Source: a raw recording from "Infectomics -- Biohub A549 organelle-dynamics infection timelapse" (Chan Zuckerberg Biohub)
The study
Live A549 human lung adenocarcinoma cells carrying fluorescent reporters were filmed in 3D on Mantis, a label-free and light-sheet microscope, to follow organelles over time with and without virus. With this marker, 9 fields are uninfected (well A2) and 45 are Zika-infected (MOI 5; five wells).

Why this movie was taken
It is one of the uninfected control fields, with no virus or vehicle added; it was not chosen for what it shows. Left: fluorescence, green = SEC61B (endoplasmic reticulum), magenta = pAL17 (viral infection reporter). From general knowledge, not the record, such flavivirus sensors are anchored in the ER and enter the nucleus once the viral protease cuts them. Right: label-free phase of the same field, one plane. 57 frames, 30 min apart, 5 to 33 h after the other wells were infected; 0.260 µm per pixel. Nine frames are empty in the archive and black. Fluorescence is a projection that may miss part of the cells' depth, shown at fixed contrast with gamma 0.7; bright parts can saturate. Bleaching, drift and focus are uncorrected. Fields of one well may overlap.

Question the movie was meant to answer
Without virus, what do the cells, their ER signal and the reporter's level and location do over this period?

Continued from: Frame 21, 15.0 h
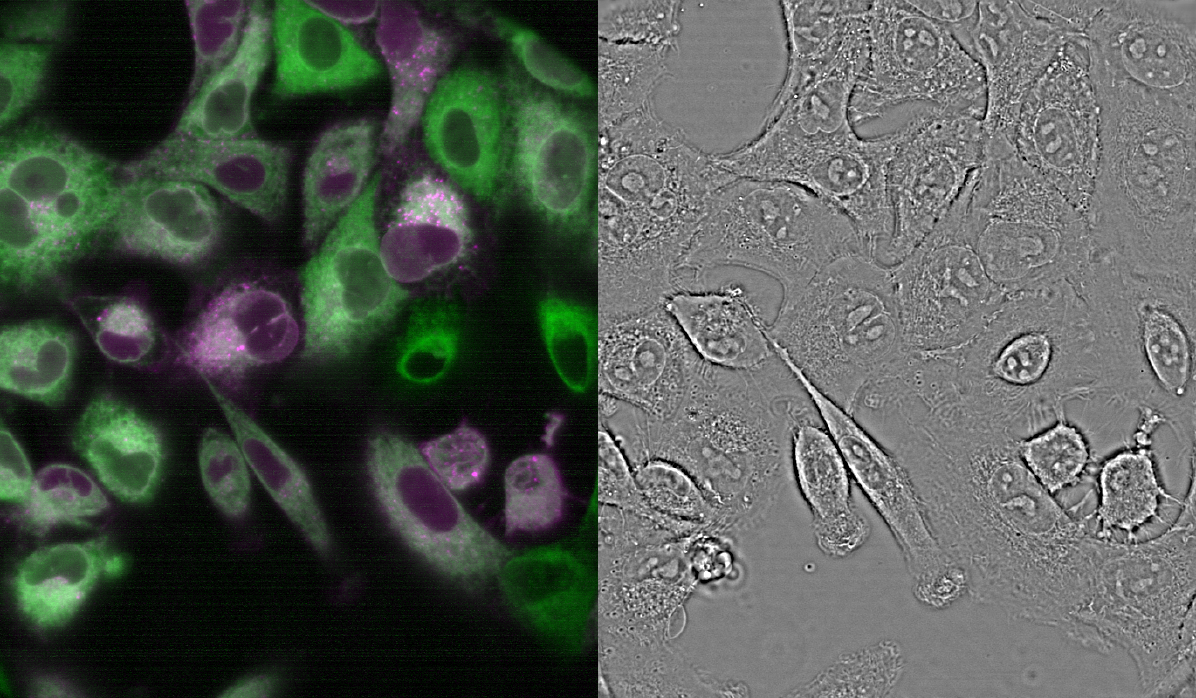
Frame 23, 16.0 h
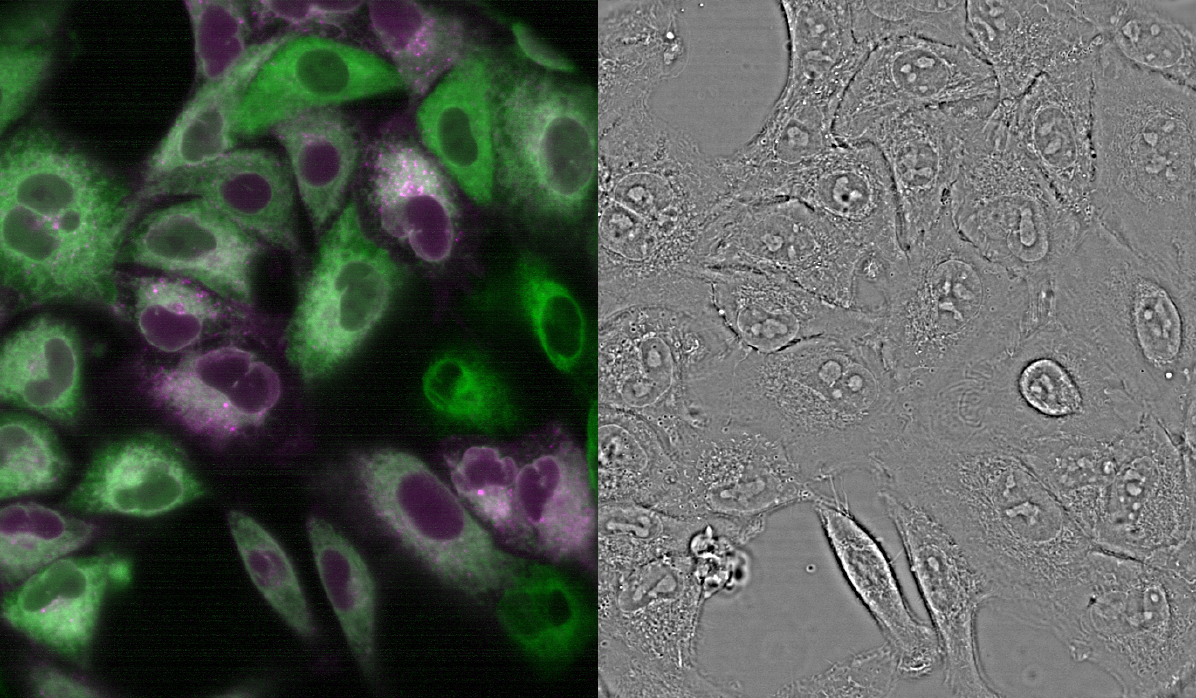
The strong expresser's division is now confirmed, and its two daughters rebuild nuclei quickly. They have already flattened by 15.5 h, with irregular nuclei that enlarge into lobed forms outlined by SEC61B at 16.0 h. Their nuclear sensor settles at about a third to a half of the cytoplasm, much as in older strong expressers. Nuclear outlines return within half an hour of the compact stage, faster than the roughly 1.5 h in the modest expressers. Respreading was also faster, so pace of mitotic exit can explain the difference without any effect of sensor level.

The compact cell's migrating daughter releases its long tail and shortens by 15.5 h. Both sisters then lie as parallel spindles, one flattening while the other stays refractile with a fold in its nucleus.

The contracted strong expresser respreads against the cleft-nucleus cell, whose fold runs deep at 15.5 h, then shortens to a notch and an isolated segment, showing that these envelope folds are mobile. A strong SEC61B expresser spreads to close a gap in the upper island. Of the two slim low-sensor cells, one flattens and the other rounds up; both keep nuclear rims, so neither is visibly in mitosis.

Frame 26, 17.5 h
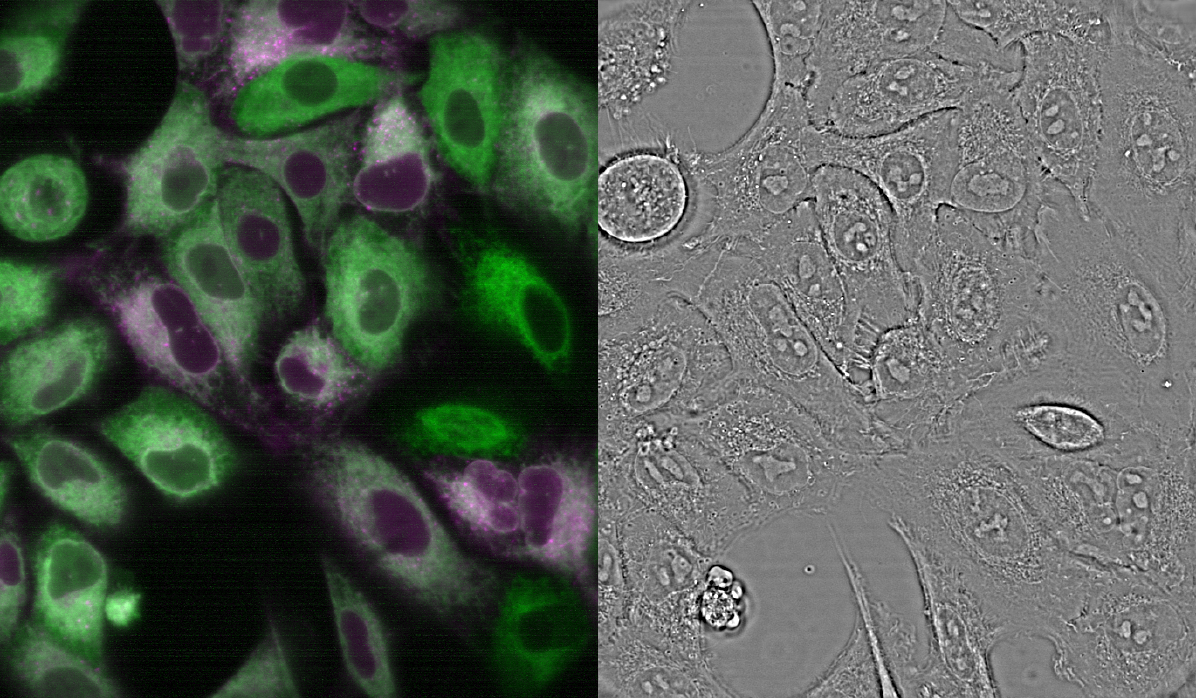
A large, weak-sensor cell at the left margin enters mitosis despite an unusual nucleus. Two big nuclear territories and a smaller round one, perhaps a micronucleus, surround sensor puncta until 16.5 h. By 17.0 h SEC61B fills between three irregular dark patches that match those territories, consistent with envelope breakdown and prometaphase. By 17.5 h the cell is a sphere held by retraction fibres, with a dark ring around an SEC61B-positive centre, probably chromosomes viewed along the spindle axis. It may be binucleate or polyploid, though one deeply lobed nucleus could look similar.

The strong expresser beside the cleft-nucleus cell slides past it and rounds compactly on its far side. The cleft-nucleus cell elongates, its notch opening into a shallow waist and its fold shrinking to short segments, again supporting a deformable single nucleus.

The rounded low-sensor cell becomes a refractile spindle without dividing, so its rounding was not mitosis. One compact-cell daughter crawls toward the field edge, trailing a thin tail. Nuclear sensor does not build up: in an undivided cell at the island's lower edge it has fallen steadily by about a third since 5.0 h, as bleaching would cause, though true loss is possible.

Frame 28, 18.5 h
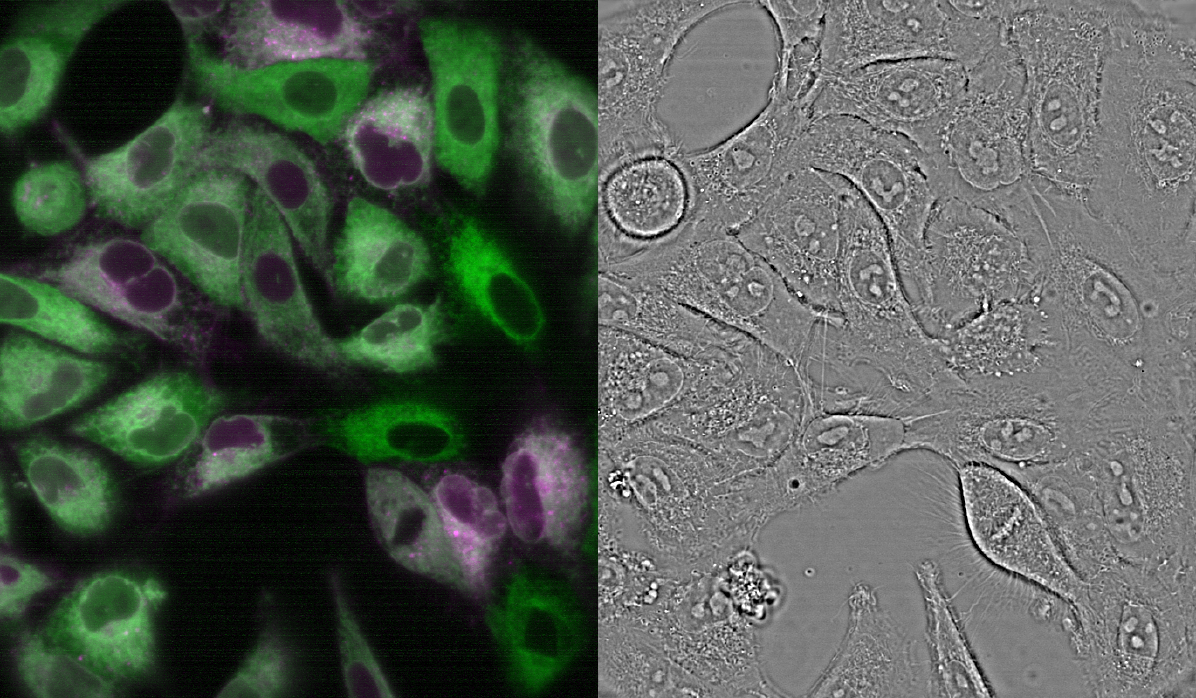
Two more uninfected cells enter mitosis, and one finishes. An SEC61B-rich island cell, flat at 17.5 h, rounds on retraction fibres by 18.0 h with a dark chromosome zone at its centre. By 18.5 h two spreading daughters have SEC61B-outlined nuclei, one lobed, with sensor below the cytoplasmic level.

At the gap, a larger cell loses its nuclear outline. SEC61B invades around irregular dark patches at 18.0 h (prometaphase), then flanks a dark bar that matches a distinct metaphase plate in phase. Sensor is not enriched on this plate; it drops there to little more than the SEC61B share, whereas the interphase nucleus held a modest excess at 17.5 h. That fits a small soluble pool kept out of packed chromosomes, and argues against both chromatin binding and overlying plasma membrane as its only source. The cell stays spindle-shaped, perhaps held by its attachments.

The left-margin cell is still round, about 1.5 h after its suspected prometaphase. Abnormal chromosome number could be delaying its spindle checkpoint.

The cleft nucleus regains two lobes across an SEC61B-lined fold, so the previous smoothing was reversible. The strong expresser that had rounded beyond it extends a process and crawls to the gap edge. The refractile low-sensor spindle flattens with its nucleus intact.

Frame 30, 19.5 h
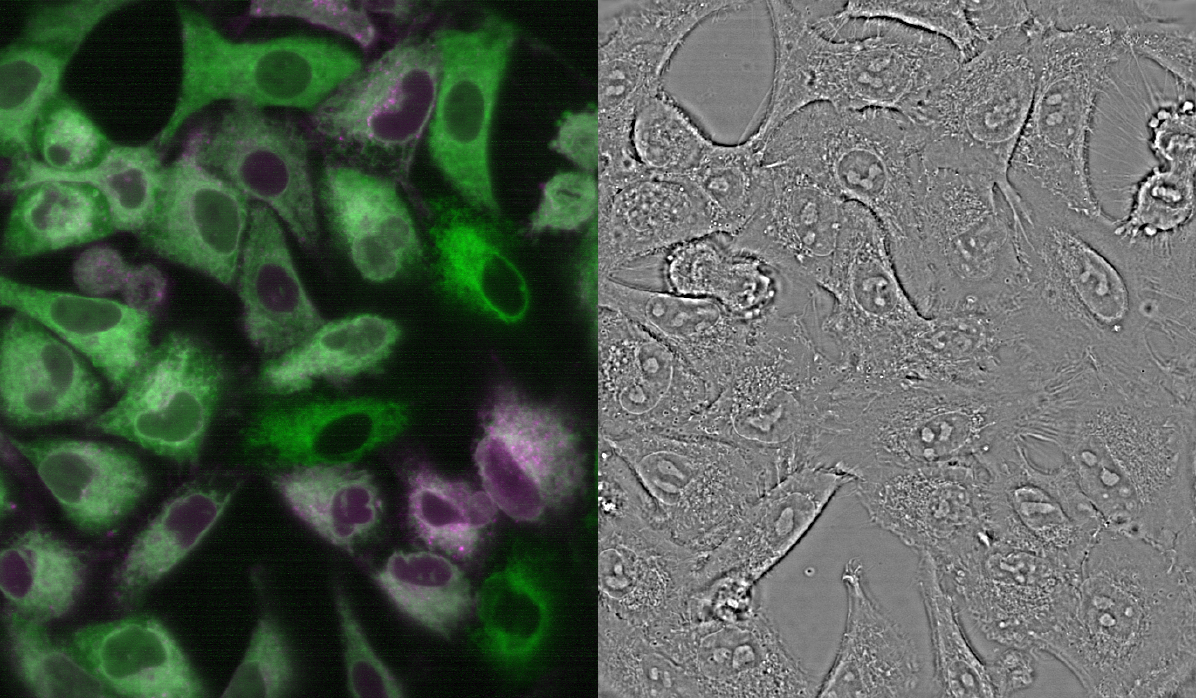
The gap cell leaves metaphase and rebuilds both nuclei within half an hour. By 19.0 h its daughters flank the former plate with SEC61B-outlined nuclei, and by 19.5 h these are larger and lobed. Their nuclear sensor recovers from the low seen on the plate to about a third to a half of the cytoplasm. This links envelope reassembly to the return of a weak nuclear pool without virus, fitting import or rapid diffusion of a minor soluble fraction, while most sensor stays cytoplasmic.

The left-margin cell does divide, about two hours after its suspected prometaphase, so any checkpoint delay was overcome. Its two daughters flatten by 19.5 h; one has a patchy nuclear region around an SEC61B-rich centre, so missegregation remains possible.

The cell with the cleft nucleus still has two lobes at 19.0 h, then becomes two compact, blebby bodies with diffuse sensor. Late mitosis is likeliest, though death is not excluded. At the right margin, a large spread cell similarly becomes two compact bodies on retraction fibres; a bar in one suggests condensed chromosomes, hence anaphase or telophase.

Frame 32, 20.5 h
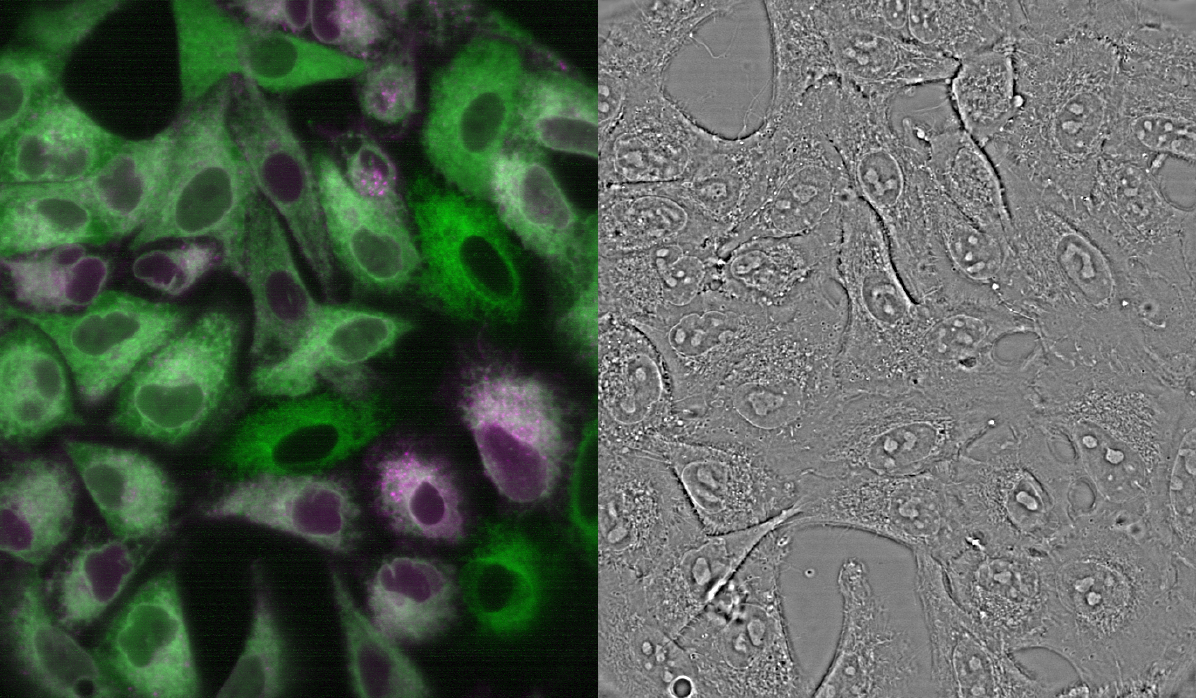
The cell with the cleft nucleus did complete mitosis, so death can be set aside. By 20.0 h its two compact bodies are cells with SEC61B-outlined, lobed nuclei, and by 20.5 h both have spread. Sensor gathers beside these nuclei in the ER-rich cytoplasm; inside it is only about a fifth of that level. The right-margin pair also flattens and rebuilds nuclei, parting across a clear gap spanned at 20.0 h by a thin strand, probably an intercellular bridge or retraction fibre.

The strong expresser near the upper margin enters and probably completes division within an hour. At 20.0 h its nuclear outline is gone: SEC61B and scattered sensor puncta surround an irregular dark zone, consistent with condensed chromosomes, and sensor is excluded there, again against chromatin binding. By 20.5 h two small cells lie apart, little rounded, puncta still clustered; the lower has an irregular SEC61B-edged nuclear area.

The left-margin daughters exchange appearances. The one that looked patchy at 19.5 h has an oval nucleus by 20.0 h, while its sister's simpler nucleus has opened into lobes around an ER- and sensor-rich centre. Early patchiness was therefore no sign of a failed nucleus, and missegregation remains unresolved.

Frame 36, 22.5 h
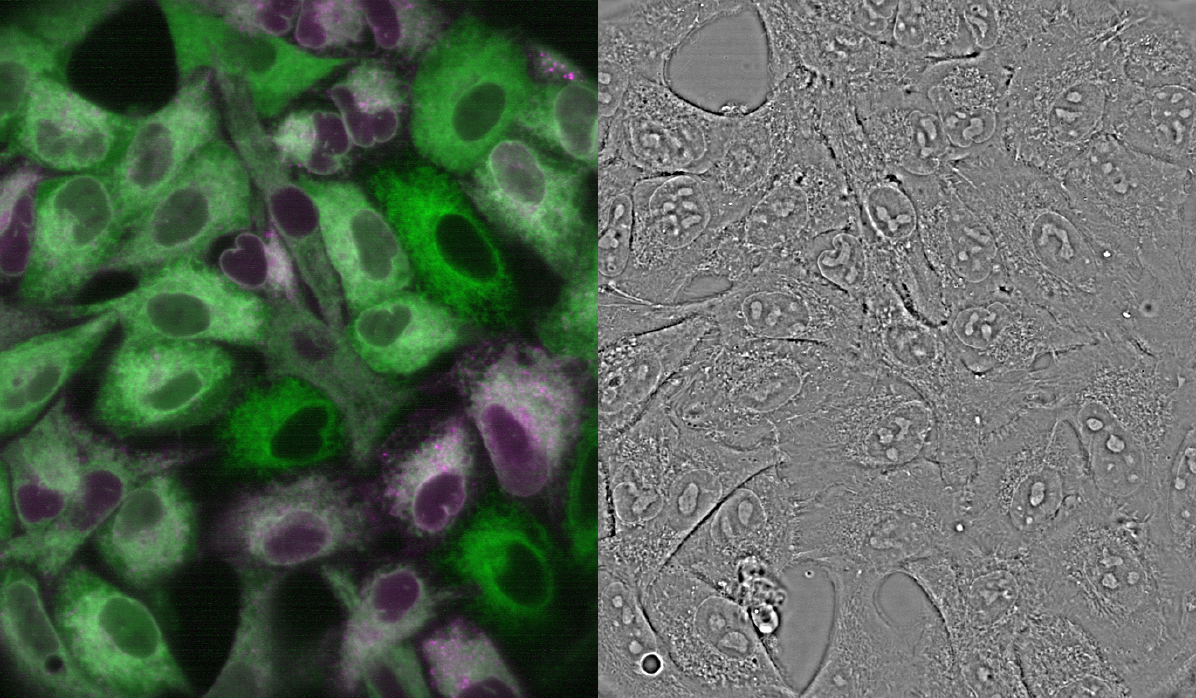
The upper-margin strong expresser did divide: by 21.0 h both daughters have SEC61B-outlined nuclei, half an hour after the puncta-rich stage. As in the other strong expressers, sensor is bright in the cytoplasm beside these nuclei and weaker inside. The lower daughter first shows one large and one small nuclear territory. By 21.5 h both nuclei are larger and deeply lobed, with SEC61B-lined folds, and remain so as the sisters press together. Lobing could mean uneven reassembly or excess envelope; missegregation is not excluded.

One daughter of the cleft-nucleus cell wedges between neighbours, its ER and puncta gathered ahead of the nucleus, which shifts from kidney-shaped to multilobed to heart-shaped. Its sister moves to the left margin with a lobed nucleus of its own. An SEC61B-rich neighbour withdraws its tail by 21.5 h, probably leaving a small ER-positive remnant, and compacts as its nucleus indents. The indentation of another SEC61B-rich nucleus eases by 22.5 h, so folding is common and reversible here.

A process broadens across the lower gap, splitting the open substrate. No new mitosis is evident.

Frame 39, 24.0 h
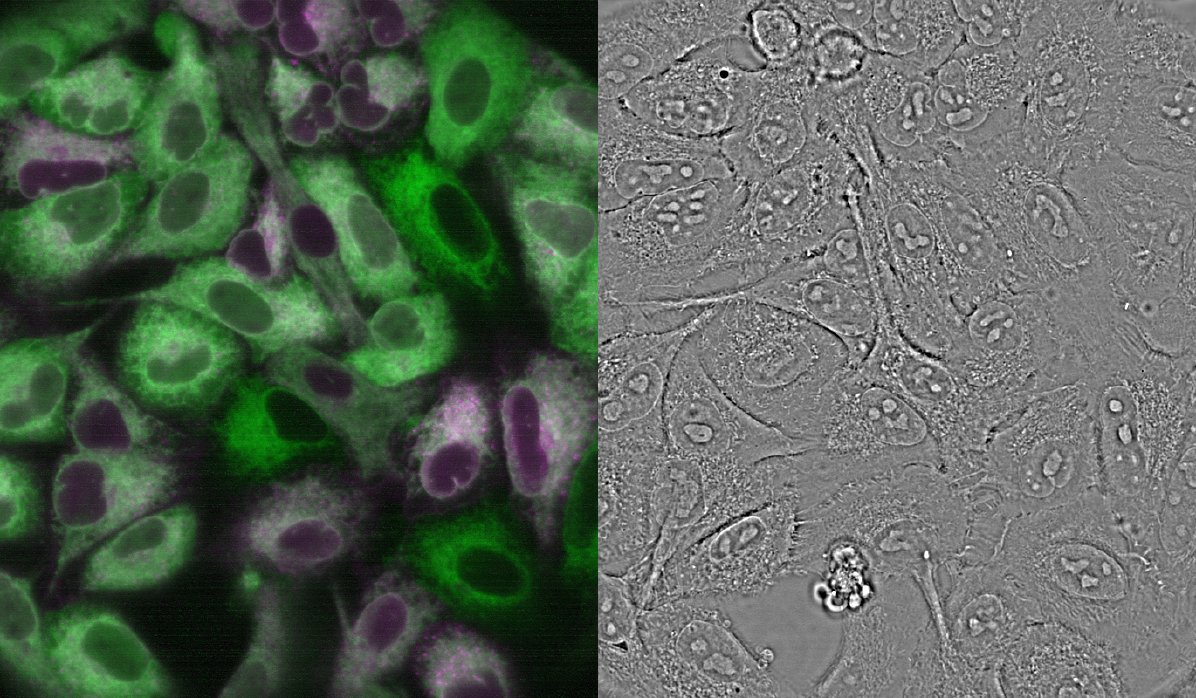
A new cell at the upper margin probably enters and completes division, while the rest of the sheet mainly crawls and reshapes its nuclei. The flat SEC61B-rich cell beside the gap draws in as a refractile, stretched body at 23.5 h. By 24.0 h two round bodies lie there, but only one is clear in SEC61B and neither shows a plate or nucleus, so detachment remains possible.

The wedged daughter of the cleft-nucleus cell reverses polarity: its ER-rich tail lengthens until 23.5 h, then retracts as ER and puncta gather on the other side of the nucleus. Its sister re-enters from the left margin with an elongated, notched nucleus. An SEC61B-rich cell becomes disc-like, its nucleus curving around dense ER, probably near the centrosome and Golgi. The upper-margin sisters stay multilobed over three hours after division, so slow smoothing or missegregation both remain open.

The refractile cluster shifts along the lower gap, carrying some SEC61B signal, which fits the loosely attached dead-cell remnant that drifted in earlier. In the strong expressers the sensor pattern is unchanged: bright cytoplasm and rim, weaker nucleus.

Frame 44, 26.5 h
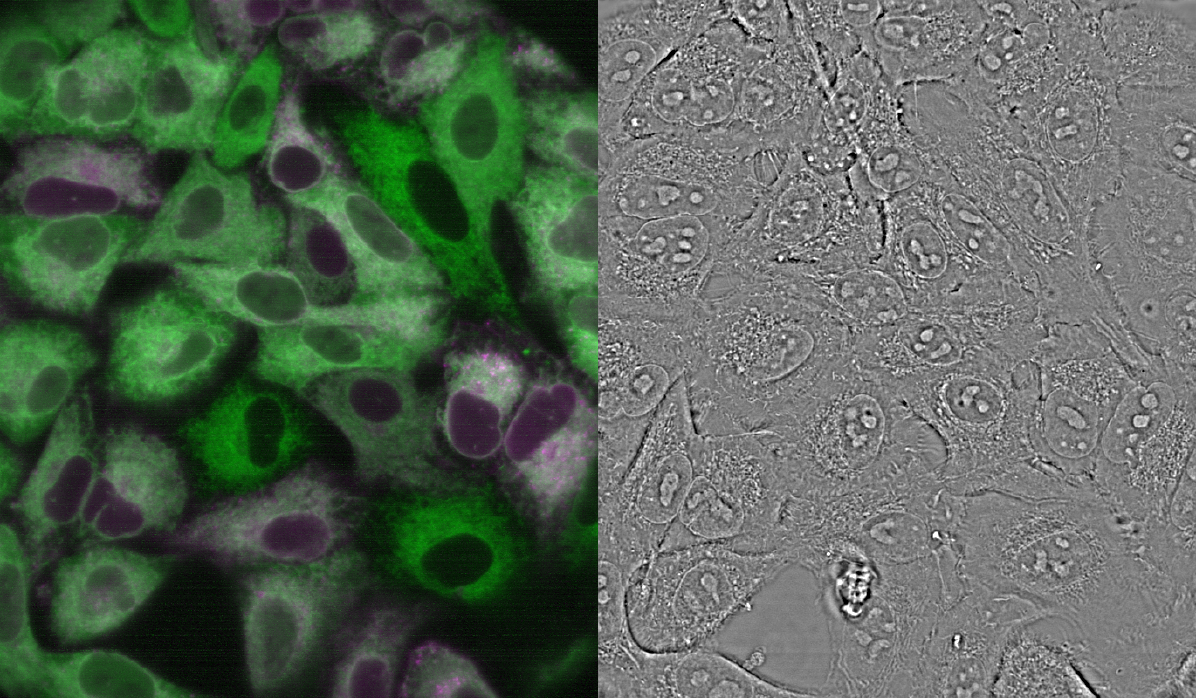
The division suspected at the upper margin is confirmed, so detachment can be set aside. By 24.5 h two separate compact, SEC61B-rich bodies are visible, and by 25.0 h each encloses a nucleus. The daughters then flatten, one into a spindle, with little sensor in cytoplasm or nucleus.

The daughter of the cleft-nucleus cell keeps its latest polarity and crawls toward the upper margin, with ER and puncta leading. Its nucleus is bilobed at 24.5 h, rounds by 25.5 h, is briefly notched, then smooths by 26.5 h, while sensor stays brighter around it than inside. The slender cell beside it withdraws both long processes and becomes compact, and an SEC61B-rich cell is drawn out sideways between neighbours, its nucleus flattening with it.

One upper-margin sister now shows a small round SEC61B-rimmed territory beside its main nucleus. This could be a micronucleus, favouring missegregation, or merely a lobe seen end-on. At the lower edge, a strong expresser draws in with scattered sensor puncta and no clear nucleus at 26.5 h, perhaps entering mitosis.

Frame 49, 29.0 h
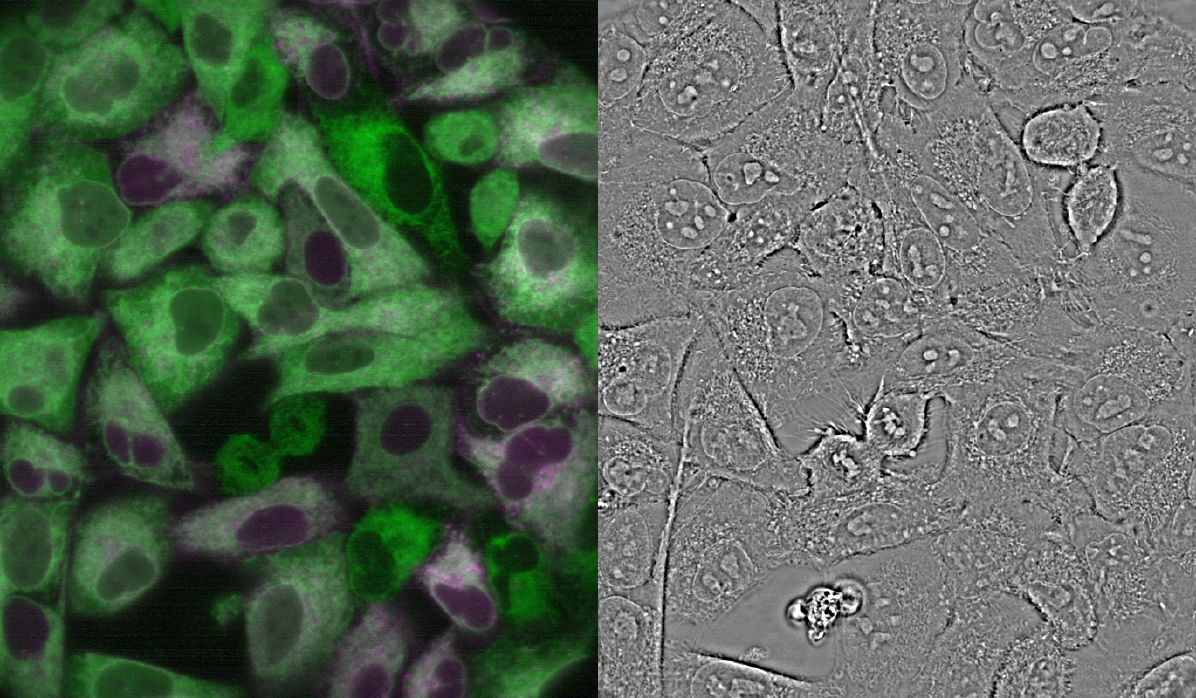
Uninfected cells are still proliferating, with five divisions in 2.5 h, perhaps a second round for cells that divided earlier, though lineages are not traced. An SEC61B-rich cell in the upper island draws in at 27.0 h, rounds with a dark chromosome bar at 27.5 h, and becomes two daughters with SEC61B-outlined nuclei by 28.5 h. A strong expresser at the lower edge divides over the same period, round at 27.0 h and in two by 27.5 h, and its daughters have rebuilt nuclei at 28.0 h, half an hour after the compact stage. One daughter then wedges between the daughters of a low-sensor, SEC61B-rich cell that divided by 28.5 h; their re-formed nuclei hold almost no sensor. Those cells have almost none in the cytoplasm either, so the contrast says more about expression than about nuclear entry.

A second low-sensor cell stays flat while SEC61B meshes around an irregular chromosome zone at 28.5 h. By 29.0 h it has become two compact bodies on retraction fibres, probably in telophase. At upper right, a teardrop-shaped cell with a central dark zone likewise splits, its daughters still refractile.

